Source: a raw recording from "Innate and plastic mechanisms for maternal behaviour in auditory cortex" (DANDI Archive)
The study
Mouse pups away from the nest emit ultrasonic distress calls, and virgin females can learn to retrieve them while co-housed with a mother and litter. The authors imaged calcium in excitatory or inhibitory neurons of female auditory cortex while playing tones, pup calls and calls made faster or slower, to ask how much sensitivity to calls is innate and how experience and oxytocin shape it.

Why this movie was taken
It is one of many recordings made to compare responses across stages (naive, first retrieval, after retrieval onset). This C57BL/6 virgin, tested for retrieval every 12 hours, had just begun to retrieve. Pup calls morphed in tempo (changed interval between syllables) were played; sound times are not stored. The session name includes call labels j1a (listed as non-prototype) and j6a (prototype), but not when each was played. One grey panel: in vivo two-photon imaging of excitatory neurons, brighter when calcium rises; the indicator is not named. About 3.9 frames per s; 58.62 s excerpt (raw frames 545-778 of 1220). Running mean of 5 frames (1.3 s) and spatial smoothing blur brief events; fixed contrast, no motion or bleaching correction; flickering grain is photon noise. Scale not recorded; the picture may be rotated or mirrored.

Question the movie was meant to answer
Do excitatory neurons in auditory cortex change brightness while morphed pup calls are played, and if so which cells, when and for how long?

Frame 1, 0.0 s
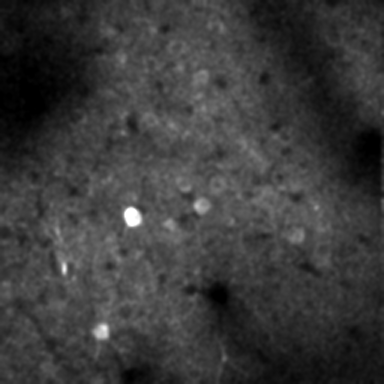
These are excitatory neurons of auditory cortex in a virgin female who has just begun retrieving pups. Sound-driven input, relayed through thalamus and reshaped by local recurrent excitation and inhibition, makes them spike; each spike opens voltage-gated calcium channels, so somatic calcium, and the indicator's brightness, tracks recent firing. In auditory cortex generally, such responses are sparse. The experiment asks which cells respond to calls whose syllable interval has been altered, and whether their tuning for tempo is widening as she learns.

At this moment most of the population looks quiet. Many somata are faint rings, as expected when a cytosolic indicator is kept out of the nucleus, set in a diffuse glow of dendrites and axons. Broad dark bands are probably blood vessels and the shadows they cast; small dark spots may be unlabelled cells or capillaries in cross-section.

A few cells stand out: one saturated soma, a second bright one with a thin process, and a short bright streak that is probably a neurite. One frame cannot separate ongoing firing from heavy indicator expression or poor health, especially where the whole soma, nucleus included, is filled. Only brightening and decay over time would reveal activity, and without sound times, its link to calls would stay unproven.

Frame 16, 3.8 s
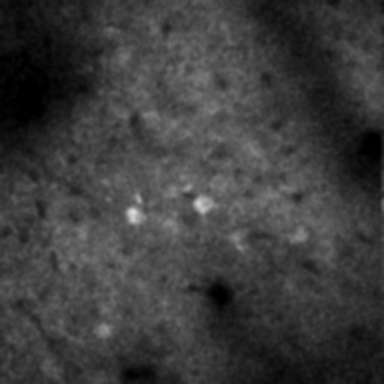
Two neurons that were already bright are probably clearing calcium, while a third fires. The left soma and the lower bright soma hold steady until about 2.0 s, then both lose a third to a half of their signal by 3.8 s, keeping their places and outlines. Unlabelled dark spots, which calcium cannot change, keep their pattern until at least 3 s, so the fall began in tissue that was still. Once spikes stop, pumps and exchangers lower calcium over seconds, which fits. The bright streak, brightest near 0.5-1.3 s, falls slightly earlier, so the three may have shared their last input.

The central soma halves by about 1.8 s, then climbs from about 2.6 s to beyond its starting level by 3.8 s, in place. Spikes admitting calcium are the likeliest cause.

From about 3.3 s the cortex starts to slide sideways, by under a tenth of a cell body's width so far. Averaging smears that slide, which probably explains why many faint rings blur. The fragments that appear beside the left soma and right of centre could mean some focus change as well.

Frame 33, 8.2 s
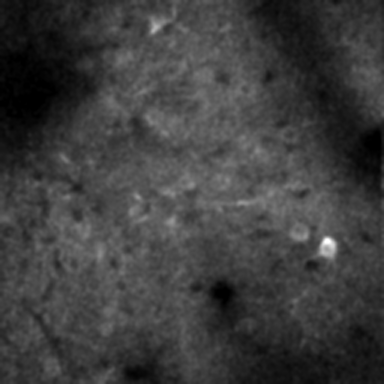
Two neurons are probably clearing calcium after firing. From 4.6 to 6.7 s the neighbouring rings and dark spots hold their places well enough to follow each cell: the central soma peaks near 4 s and falls nearly to background, while the left soma continues a slower decline and remains a weak disc. Pumps and exchangers remove calcium and the indicator releases it over seconds, so this gradual fall fits the end of two transients. The cortex slid sideways by about a tenth of a cell body's width around 4 s, too little to explain a fall lasting three seconds, although a slow settling of focus could contribute.

Between 7.4 and 8.2 s, a soma at the right lights up abruptly beside a ring-shaped neighbour that stays put. That could be a strong burst of spikes. However, a long neurite and a branched process appear almost together, the left soma breaks into fragments, and dark spots change shape, so a real depth shift probably brought in different structures too. A decay with stable surroundings would favour firing; a link to calls remains unproven.

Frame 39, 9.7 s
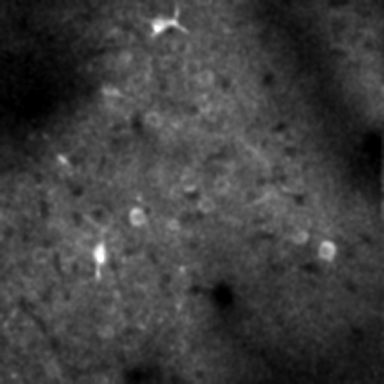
Three excitatory neurons are probably active while the cortex drifts back toward its earlier depth. By 9.7 s faint somatic rings reappear, the long neurite vanishes, the left soma turns from fragments into a whole ring, and the pattern of unlabelled dark spots nearly returns to that of 5-7 s. Yet the right soma, the branched cell near the top and the lower-left soma, all faint or invisible then, are now bright. A plane merely returning would not light them, so calcium entry during spikes is the likelier cause, though the match in depth is imperfect.

The right soma peaks near 8.7 s and dims from about 9.0 s until its darker nucleus shows, keeping its place and outline, which fits clearance. The branched cell peaks around 9.2 s, its processes bright together with its body, as expected when spikes carry calcium into dendrites. The lower-left neuron emerges around 9.0-9.2 s and climbs to saturation by 9.7 s.

The ring-shaped neighbour of the right soma still thins to a crescent, so some change of section continues. The slide has also carried the field sideways by about a fifth of a cell body's width.

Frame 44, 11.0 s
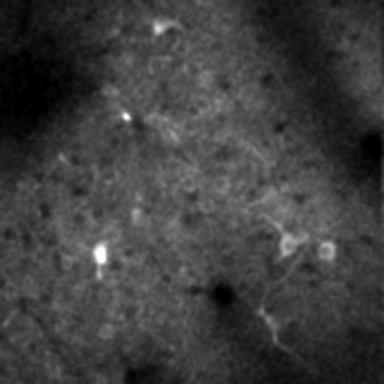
A neuron beside the right soma is probably starting a strong burst, just as the tissue begins to shift again. Its cell body, dark nucleus and several dendrites emerge together from about 10.5 s and sharpen by 11.0 s, as expected when spikes carry calcium through soma and dendrites. The unlabelled dark spots still match their earlier pattern until about 10.8 s, so the onset seems to precede most of the shift. A long neurite appears at the same time; its connection to this cell is unclear. A small bright spot next to a dark spot higher up also climbs within a second and could be a neurite firing.

Some changes do need a changed section: the left soma shrinks to a fragment and several central rings fade. The new neuron was not visible even as a resting ring before, so part of its arrival may be movement into focus.

The right soma keeps its position and ring shape while dimming, and the branched cell near the top loses its finer branches as its body fades, so both are probably clearing calcium. The lower-left soma stays saturated, which hides any rise or decay.

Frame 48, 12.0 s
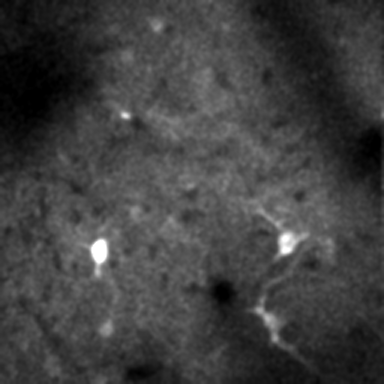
The dendrite-bearing neuron is probably firing strongly while the cortex moves. It brightens continuously, in place and with the same outline and main dendrites as at 11.0 s, until its dark nucleus is partly masked. Calcium entering through soma and dendrites during a burst would do this.

The surroundings nevertheless fail the stability test. The unlabelled dark spots depart further from their usual pattern, its ring-shaped neighbour fades to a smudge by 12.0 s, and the field slides sideways by roughly a tenth of a cell body's width. So there is a sideways component as well as a probable depth change, and a brighter section of the cell could add to the rise.

The lower-left soma's saturated area widens and a side process appears, along with a thin curved neurite and a brighter soma below it. The long neurite thickens at a branched swelling, possibly the edge of another cell body. The small bright spot higher up peaks near 11.4 s and dims in place. The cell near the top loses its process as its body keeps dimming, which fits clearance after its earlier burst.

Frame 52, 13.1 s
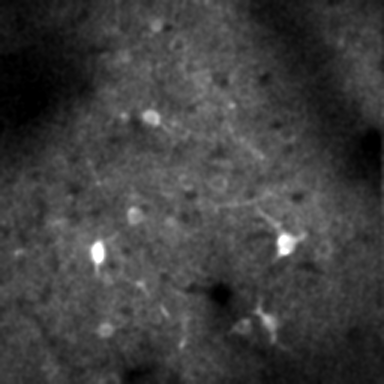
The cortex has probably moved in depth again, this time perhaps back toward an earlier plane. From 12.5 s, a soma beside an unlabelled dark spot emerges with a thin process while the small bright structure across that spot fades. Together with this, the left soma becomes a whole cell, faint rings sharpen centrally, and the long neurite below the dendrite-bearing neuron disappears. Such an exchange of structures fits a shift smoothed by averaging better than many cells firing at once. The smudge beside the dendrite-bearing neuron is a faint ring again, and the field slides back part of the way sideways, both consistent with a return.

The dendrite-bearing neuron is now the best candidate for firing. Its soma brightens until more of it saturates, while its outline and main dendrites hold through the shift. Calcium entry during spikes could add to this, but a brighter section of the cell would look similar. The lower-left soma's saturated area narrows; a changed section or calcium clearance could explain that.

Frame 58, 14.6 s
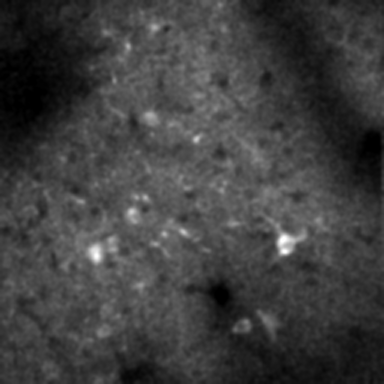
The cortex probably jumped to another depth after about 13.6 s, so most of these changes need no change in firing. Short neurite pieces and bright spots emerge from about 13.8-14.1 s near the left soma, centrally and near the top, and strengthen through 14.6 s. Meanwhile the upper soma fades and loses its process, the central rings break up and the long neurite disappears. This shared ramp over roughly a second fits averaging across one quick shift. Dendritic calcium signals could brighten the pieces, but would not remove rings or reshape unlabelled dark spots.

The lower-left soma drops below saturation, loses its lower process and broadens as a fainter body emerges beside it, so the plane probably cuts near its edge. Calcium clearance could add to the dimming.

The dendrite-bearing neuron keeps its position and its stout dendrite but dims, its paler centre becoming clearer. That could be calcium clearance after firing, but with its ring neighbour fading too, a changed section is equally plausible.

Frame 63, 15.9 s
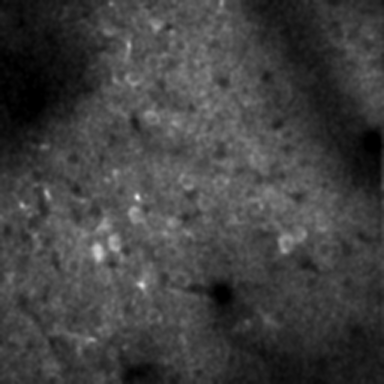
The dendrite-bearing neuron is probably clearing calcium after its burst. It falls smoothly from saturation to a modest ring with a dark nucleus, holding its position, and the fall is already longer than the 1.3 s averaging. A quick shift would give a single ramp, whereas this decline runs on while other structures come and go. The lower-left soma falls in the same gradual way as its companion beside it becomes a distinct cell, so clearance probably contributes there too.

The cortex has probably settled back toward its usual depth as well. Between about 14.8 and 15.9 s the unlabelled dark spots return close to their usual pattern, the central neurite pieces fade together and two faint central rings sharpen. The pair of cells beyond the large dark spot nearly vanishes, by dimming, refocusing or both.

A second ring beside the dendrite-bearing neuron, where the stout dendrite lay, shows as the glare falls, so part of that "stout dendrite" was the edge of this neighbour. A spot near the left soma brightens as its twin disappears, so a neurite crossing the plane is likelier than a dendritic calcium signal.

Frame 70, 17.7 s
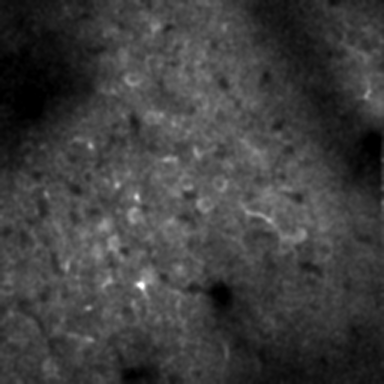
Two neurons are probably finishing their calcium clearance while another builds up. The dendrite-bearing neuron and the lower-left soma both sink almost into background by 17.7 s, continuing falls that began near 14 s. Declines that last three seconds outlast the averaging and fit slow calcium removal, although the lower-left outline dissolves and a fragment emerges below it, so leaving focus may add.

The small bright structure below is the best candidate for firing. It has been rising gradually for several seconds and now saturates in place, gaining a process and a pale body beside it, as if calcium were filling more of one neuron; better focus is less likely now that the unlabelled dark spots keep their pattern.

Between 16.4 and 17.4 s a curved neurite emerges and reaches the ring beside the dendrite-bearing neuron, and brief neurite pieces appear centrally and beyond the broad dark band. With the dark spots nearly steady, these could be dendritic or axonal calcium signals, but so thin a process can also enter focus with a very small shift. The left soma and the spot above it hold shape and brightness.

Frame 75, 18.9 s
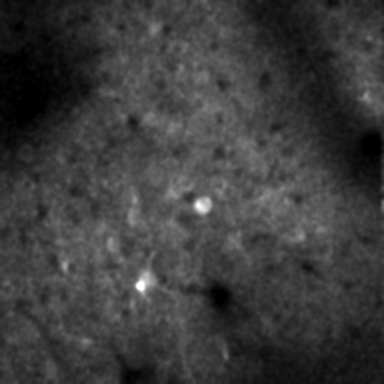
One centrally placed neuron is probably firing, the strongest candidate so far. At 17.7 s its soma is a faint ring; from 17.9 s it brightens steadily into a filled disc, near saturation by 18.9 s, keeping its position beside an unlabelled dark spot. It sits where the central soma brightened at 3.8 s, so this is probably a second burst of the same cell. Spikes admitting calcium would brighten the whole cell. A plane grazing past the nucleus could also fill the ring, but would less easily make the soma so much brighter than its earlier rim.

The surroundings are now steadier: the unlabelled dark spots keep their pattern and the tissue slides sideways by only a small fraction of a cell. The curved neurite, central neurite pieces and upper ring fade over the same second, and the left soma narrows, so a slight focus change remains possible.

The pale body beside the saturated structure brightens and gains a process on its far side. Soma and processes rising together in steady tissue make firing more likely than movement into section.

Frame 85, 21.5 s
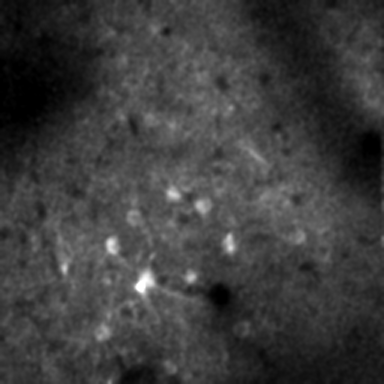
Several excitatory neurons are probably firing in a staggered sequence, the clearest activity so far. The central soma peaks near 20 s, stays bright to about 20.7 s, then fades by 21.5 s with its outline and place kept. Its neighbour across the unlabelled dark spot rises from 19.5 s, saturates by about 20.5 s and fades with it. A small soma near the large dark spot brightens from 20.5 s, and two more, beside the left soma and farther across, climb mainly from 20.7 to 21.5 s.

The strongest is the saturated cell with the pale body. By 21.5 s it fills as one bright soma, and thin dendrites fan out from it, one reaching toward the large dark spot and another toward the lower soma. Dendrites lighting up with their soma fit back-propagating spikes carrying calcium outward. Unlabelled dark spots keep their pattern meanwhile, which argues against a depth shift and supports separate onsets as firing.

The order could reflect different call preferences or local recurrent drive; without sound times, neither is shown.

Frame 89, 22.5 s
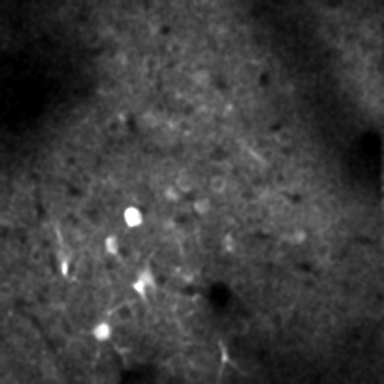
Two excitatory neurons are probably firing strongly, and both were bright at the start of the excerpt. The left soma, the same cell that was saturated at 0.0 s, is a faint ring at 21.5 s, brightens at 21.8 s and saturates across its body by 22.3-22.5 s, in place and with its round outline kept. The lower soma climbs almost in step. The streak-like structure with its thin neurite, also bright at 0.0 s, rises with them. Spikes letting in calcium would brighten existing cells this way, and three structures returning together suggests shared input or mutual excitation. The ramp is about as long as the averaging, so the true onsets may have been sharper.

The oval companion of the left soma, which rose just before, dims only slightly. The saturated cell with radiating dendrites begins to fade. A branched cell at the lower edge brightens too; unlabelled dark spots keep their pattern, so it is probably active and not newly in focus.

The small soma near the large dark spot fades into smaller pieces. The earlier central pair keeps dimming with recognisable outlines, which fits clearance.

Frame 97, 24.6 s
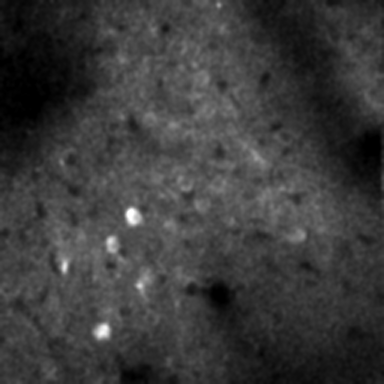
The left soma is probably clearing calcium after its second burst. It stays saturated to about 23.8 s, then dims by 24.6 s until uneven brightness shows inside its round, fixed outline. Its oval companion barely changes, so a general loss of signal is unlikely. Saturation hides when the decline began, and a slow fall is expected as pumps and exchangers remove calcium and the indicator releases it.

The lower soma peaks near 22.8 s and eases only slightly, so it may still be spiking or clearing slowly. The streak-like structure stays bright to about 24 s and then falls, keeping company with these two cells.

The neuron with radiating dendrites dims and its fine processes disappear, and the branched cell at the lower edge fades from its peak near 22.8 s. Unlabelled dark spots keep their pattern throughout, so both falls are probably clearance. Thin dendrites hold little indicator and would sink into the background first, which can make a fading cell look as if it were losing its branches.

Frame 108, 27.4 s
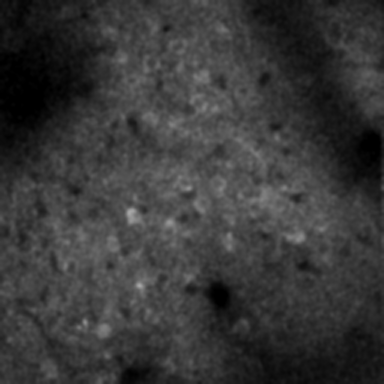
Several excitatory neurons are probably clearing calcium together after firing, the cleanest decay so far. The two brightest round somata, left and lower, fall smoothly from near saturation at 24.6 s to modest discs by 27.4 s, with decay constants of roughly 2-3 s. The oval soma between them fades faster, approaching background by about 26.4 s, and the streak-like structure falls with it. All hold their places and largely keep their outlines. The fall lasts longer than the 1.3 s averaging, so one quick shift would not produce it, while central rings and the crescent-shaped cell at the right persist, arguing against general bleaching. This fits slow calcium removal and indicator release after spiking stops.

Having risen within about a second of each other, these cells now decline together, so shared input is a reasonable guess; no link to calls is shown.

Unlabelled dark spots keep their pattern throughout. Brief neurites near 25.6-26.4 s, and a few fragments and a ring beside the large dark spot by 27.4 s, could be weak activity or very small focus changes; neither is large enough to explain the shared decay.

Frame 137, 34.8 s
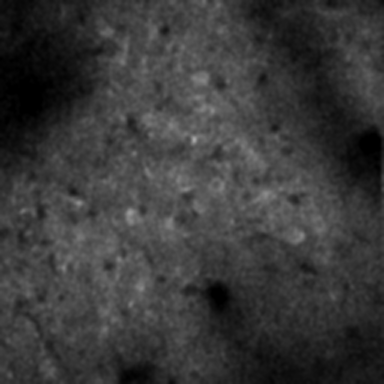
A group of neighbouring excitatory neurons has probably fired again almost together and then cleared its calcium, leaving the population mostly quiet. The neuron with radiating dendrites and its pale body brightens from about 27.9 s, the lower soma from about 28.2 s, and the streak-like structure and the oval soma with them; all peak near 29.2-29.4 s. The lower soma then falls through 31.2 s to near background by 33.5 s, holding its place and round outline. This second rise interrupted the clearance of the previous burst. The dendrite-bearing cell dims within about two seconds.

Short neurites appear around these cells with the burst and are mostly gone by 29.9 s. Unlabelled dark spots keep their pattern, so these are probably dendrites and axons carrying calcium and need no depth shift. The near-common timing suggests shared input to the same set that was active after 21 s, though the left soma does not join.

The left soma, the crescent-shaped cell at the right and two central rings persist, arguing against general bleaching. Brief streaks at 32.3 s and fragments by 34.8 s could be weak neurite activity or slight focus change. A link to calls remains unshown.

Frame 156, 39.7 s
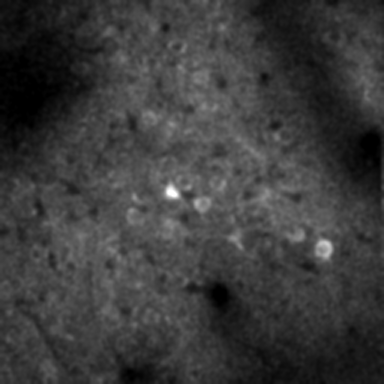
Excitatory neurons are probably firing again after the quiet spell, in staggered order. The clearest is the round right soma, the cell that fired around 8.7 s, beside its dimmer, partly ring-shaped neighbour. It is a faint ring at 36.3 s, brightens strongly by 37.4 s, saturates around its nucleus by 38.1 s, then fades through 39.7 s with its place and outline kept. Since the rim itself brightens around a still-visible nucleus, calcium entry during spikes followed by clearance fits better than a changed section. The neighbour only dims slightly and becomes more crescent-like.

The compact central cell appears by 37.4 s and keeps brightening to saturation by 39.7 s, as the round soma declines. The central soma across the unlabelled dark spot follows more weakly, rising mainly from 38.9 s. They occupy the same places as the pair active around 20 s, so these are almost certainly the same two neurons, now in the reverse order. That weakens any idea of a fixed sequence between them.

Unlabelled dark spots keep their pattern, so the branched process emerging from about 38.1 s is probably a minor signal or slight focus change. Whether calls drove this sequence remains unknown.

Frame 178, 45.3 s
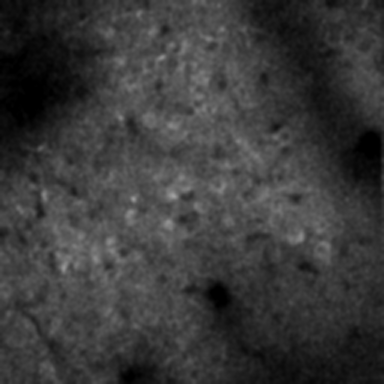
Several neurons are probably alternating between brief firing and clearance in steady tissue. The central soma across the unlabelled dark spot fades to a faint ring by 42.5 s and stays faint. The compact cell beside it falls from about 40.5 s, reaches a low near 43 s, rises again to a second peak near 44 s, then fades by 45.3 s; since unlabelled dark spots keep their pattern, that second rise is probably renewed spiking. The right soma declines overall from its burst, with small rises on the way, keeping its ring shape to 44.3 s.

The oval soma beside the left soma, active after 21 s, brightens again from about 42 s, peaks near 43.3 s and dims by 44.3 s with its outline held. A small elongated structure saturates at 42.5 s, then fades in place over about a second. It is where a spot flashed near 11.4 s, so it is probably a recurrently active neurite or the edge of a cell.

The field slides sideways by less than a tenth of a cell body around 41 s, and faint neurites come and go, so slight focus changes remain possible. By 45.3 s most of these cells have simply become dim.

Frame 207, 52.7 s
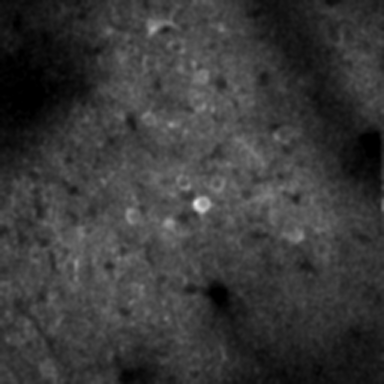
Several excitatory neurons probably fired again in a staggered order, ending with a burst in the central soma across the unlabelled dark spot from the compact cell. That soma is a faint ring at 50.2 s, then brightens through 51.5 s until its rim saturates around a still-visible nucleus at 52.7 s. Two nearby rings stay put, so calcium entry during spiking fits better than a changed section.

The round right soma brightens by 46.6 s, stays bright to about 48.5 s, then fades almost into background by 51.5 s while its crescent-shaped neighbour persists: renewed firing and clearance. A small spot above the left soma saturates near 47 s and fades. The compact cell peaks near 48.4 s and nearly vanishes by 51.5 s; its outline seems to shrink as it dims, as expected when only the brightest part stays above background.

The branched cell near the top flares near 50.2 s and again, more weakly, near 52 s, and the branched cell at the lower edge peaks with the first flare. Unlabelled dark spots keep their pattern, so these are probably bursts of cells seen active earlier and need no depth shift. A call-driven rhythm remains unproven.

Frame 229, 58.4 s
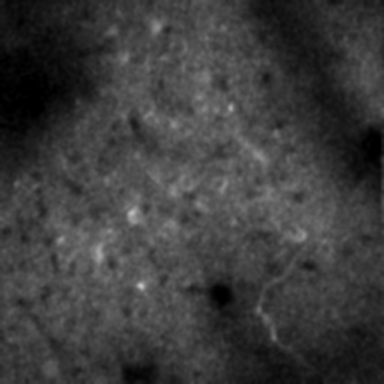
Excitatory neurons probably fired in another staggered sequence before a final depth shift disrupted the view. The central soma that ended the last burst stays bright to 53.8 s, then falls to a faint ring by 55.5 s, beside two central rings that persist, so calcium clearance is likely. Overlapping with it, the left soma goes from a modest ring to saturation near 54.3 s, then dims with its round outline kept: a third strong burst of this cell, this time without the lower soma or the streak that joined it before. Its partners therefore vary.

At 55.5 s the compact cell, the right soma and the branched cell near the top brighten together, then fade. The steady central rings and dark spots leave room for shared input. The small core of the neuron with radiating dendrites brightens near 57.6 s, just before the tissue moves.

By 58.4 s the rings dissolve and the field slides sideways as a long curved neurite appears, in the same place as the one seen around 12 s. It probably entered the plane, since unlabelled spots change with it, though movement-linked activity cannot be excluded.

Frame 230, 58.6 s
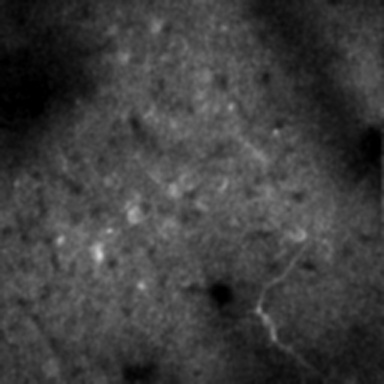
The cortex is probably still moving, and no cell shows a convincing new burst. In this single frame step, an elongated soma fragment brightens and broadens beside a small unlabelled dark spot, and two small spots near it strengthen. It lies exactly where the lower-left soma was bright from about 9.7 to 14 s, so this is probably the same neuron. The core of the neuron with radiating dendrites dims, while the left soma dims slightly as its outline fills out. Gains and losses together fit a changing section.

The long curved neurite keeps its course and becomes a little clearer along its lower stretch. It too was last seen near 12 s, and the tissue has again slid sideways in a similar direction. The return of both structures with similar movement supports the reading that they lie just outside the usual plane. Calcium entry linked to movement or arousal could add, but the excerpt ends before any decay could test that.

Across the excerpt, staggered and repeated firing in a few excitatory neurons is likely, but its link to the morphed calls, or to learning, stays untested here.

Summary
Excitatory neurons of auditory cortex admit calcium when they spike, then clear it over seconds, so a soma that brightens and fades in place reports a probable burst. In this newly retrieving female a few neurons at a time probably did so, often the same ones repeatedly, while most stayed faint rings. The left and lower somata were bright at 0.0 s and cleared from about 2 s as the central soma fired near 4 s. From about 3.3 s the tissue slid sideways, by at most a quarter of a cell body, and between about 7 and 15 s it probably also changed depth; bright cells at 8.7-13 s are therefore less certain, although their smooth decays fit clearance. From about 16 to 57 s the unlabelled dark spots kept their pattern. In that stable period the central and compact cells fired near 20 s, a neuron with radiating dendrites near 21.8 s, the left and lower somata again at 22.3-23 s, and a nearby group near 29.3 s. After a quiet spell at 34.8 s, bursts returned at 37-44 s and 46-56 s, before another shift by 58.4 s.

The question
Partly. Some excitatory neurons do change brightness, probably through firing. The best cases are the left soma (saturated 22.3-23.8 s, cleared by 27.4 s; again at 54.3 s), the lower soma (22.8 s and 29.4 s), the central soma (20.0 and 53.2 s), the compact cell (20.5, 40.2, 44.0, 48.4 and 55.8 s) and the right soma (38.1, about 47 and 55.7 s). Signals stayed above half height for about 2-5 s and decayed with constants of roughly 1-3 s, but saturation, averaging and slow clearance hide how long spiking lasted. Whether calls drove any of it cannot be answered: sound times are missing, and there is no identified silent period. Nothing here separates prototype from non-prototype tempos.

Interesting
1. The left soma, the lower soma and a streak-like structure were bright together at 0.0 s and again at 22-24 s, and the lower soma and streak rose together near 29 s. In another recording of the same field the streak again rose with the left or lower soma, though those two somata were only weakly linked. They may belong to one locally connected or commonly driven group. Confidence is moderate; aligned sound times and trial-to-trial correlations, including in silence, would test it.

2. The lower-left soma and a distant long neurite were bright together only when the tissue was moving, near 12 s and at 58.4 s. In the other recording both also lit up together, near 48 s, during a slight slide with little sign of a depth change, then decayed over seconds. They may lie just outside the usual plane, or fire with movement or arousal; sound-triggered and spontaneous twitches both engage mouse auditory cortex (PMC13326863). The pairing is clear, the cause a guess. Face and body recordings with a depth stack would test it.

3. The central soma and the compact cell, on either side of one unlabelled dark spot, fired around 20 s, 40 s and 48-53 s, but the leader changed and they were usually out of step. They might have different tempo preferences. Confidence is high that they are the same two cells, low about the reason. Repeated, randomised calls and silence would test it.

